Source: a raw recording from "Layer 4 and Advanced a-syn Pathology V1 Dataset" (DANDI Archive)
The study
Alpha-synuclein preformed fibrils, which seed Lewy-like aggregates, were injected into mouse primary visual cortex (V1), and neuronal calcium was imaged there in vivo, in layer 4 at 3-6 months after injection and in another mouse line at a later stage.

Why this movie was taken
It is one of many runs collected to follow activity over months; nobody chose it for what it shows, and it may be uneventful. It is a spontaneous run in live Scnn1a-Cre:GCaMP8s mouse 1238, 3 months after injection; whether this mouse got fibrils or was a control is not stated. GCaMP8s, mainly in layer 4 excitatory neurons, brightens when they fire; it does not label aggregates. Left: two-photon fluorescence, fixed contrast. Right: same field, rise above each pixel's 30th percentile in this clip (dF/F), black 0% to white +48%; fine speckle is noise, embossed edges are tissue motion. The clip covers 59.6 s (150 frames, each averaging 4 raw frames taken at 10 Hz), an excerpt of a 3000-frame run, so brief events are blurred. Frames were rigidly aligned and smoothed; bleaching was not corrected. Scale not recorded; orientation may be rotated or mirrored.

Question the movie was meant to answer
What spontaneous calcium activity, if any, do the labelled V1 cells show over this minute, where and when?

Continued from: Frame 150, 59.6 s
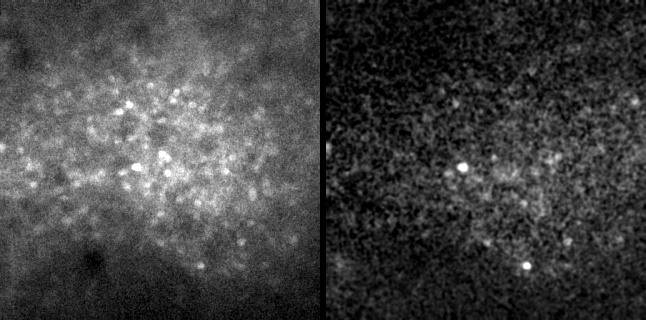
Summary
Layer 4 excitatory neurons relay thalamic input through recurrent cortical loops and fire even without patterned stimulation. Spikes admit calcium, and GCaMP8s reports it. Over this minute, activity passed between small, changing sets of cells while most labelled somata stayed near baseline. An edge neuron was active at 0–5 s, and two margin neurons, a cluster neuron and several flank cells from about 9 to 15 s. An upper-cluster soma led at 15–17.6 s, one margin neuron returned at 19–23 s, two edge neurons led around 25 s, another upper-cluster soma at 28–33 s and the other margin neuron, below the centre, at 33.6–37 s. The lower of the two edge neurons came back to dominate at 45–51.6 s, partly alongside a third upper-cluster soma, and two new cells surged at 59.2–59.6 s. Some rises lasted about a second; others lasted several, probably through repeated spiking. Field-wide swings of up to about 15% either way reached poorly labelled tissue in nearly the same proportion, and somata repeatedly softened, so imaging fluctuation and focus changes, not network recruitment, probably explain most diffuse changes and part of the apparent lulls.

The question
The labelled cells show sparse, staggered, recurring somatic calcium rises across the patch. About fifty somata clearly rose at some point, but at most eight did so at once, no more than independent timing would give, so no population event is established. The movie answers the question partly. Individual activity is clearest where somata stay bright against a falling or low background: 15.2 s (upper cluster), 20.4 s (margin neuron), 25.2 s (edge cells and one below the centre), 36.8 s and 50.4–51.2 s. The final pair, at 59.2–59.6 s, also brightens in raw fluorescence. Apparent group rises at 6.0, 19.6, 52.8, 56.0 and 59.2 s coincide with soft focus, refocusing or field-wide brightening, so local synchrony and neuropil activity remain unresolved. Spike counts cannot be read, and with treatment unstated, nothing here can be attributed to alpha-synuclein.

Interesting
1. Several neurons recur after long gaps. One margin neuron is active at 8–16, 19–23 and 53–54 s, the other at 9–13, 31 and 33.6–37 s, the lower edge neuron at 22–27 and 45–53 s, and the edge neuron of 0–5 s again at 49 and 53 s. A subset may be more excitable or better driven. Confidence is high that the same cells return, low in why. Test by tracking cells through all 3000 frames and comparing participation with rate-matched shuffles.

2. Several cells stay raised for 2–7 s, although in layer 2/3 of visual cortex GCaMP8s typically falls by half within about 0.14 s once a response ends (PMC10060165). Arousal-linked drive, slow recurrent activity or impaired calcium clearance could each explain this. Prolonged rises are likely; their cause is unknown. In another fibril model, layer 2/3 somatosensory neurons became more active and more synchronous nine months after injection (PMC8643497), so group comparison matters. Test with faster imaging plus cell-attached recording, alongside pupil and running measurements, in fibril and control mice.

3. Some of the brightest somata, especially at the cluster centre, show little rise for long periods, yet one of them bursts strongly at 21.6–23 and 30.4 s. They may be strongly expressing, unhealthy, or so steadily active that the percentile baseline hides their firing. Confidence in the pattern is moderate, in any cause low. Test with baselines from the full run, a calcium-insensitive co-label, nuclear-filling checks and post hoc phospho-synuclein staining.

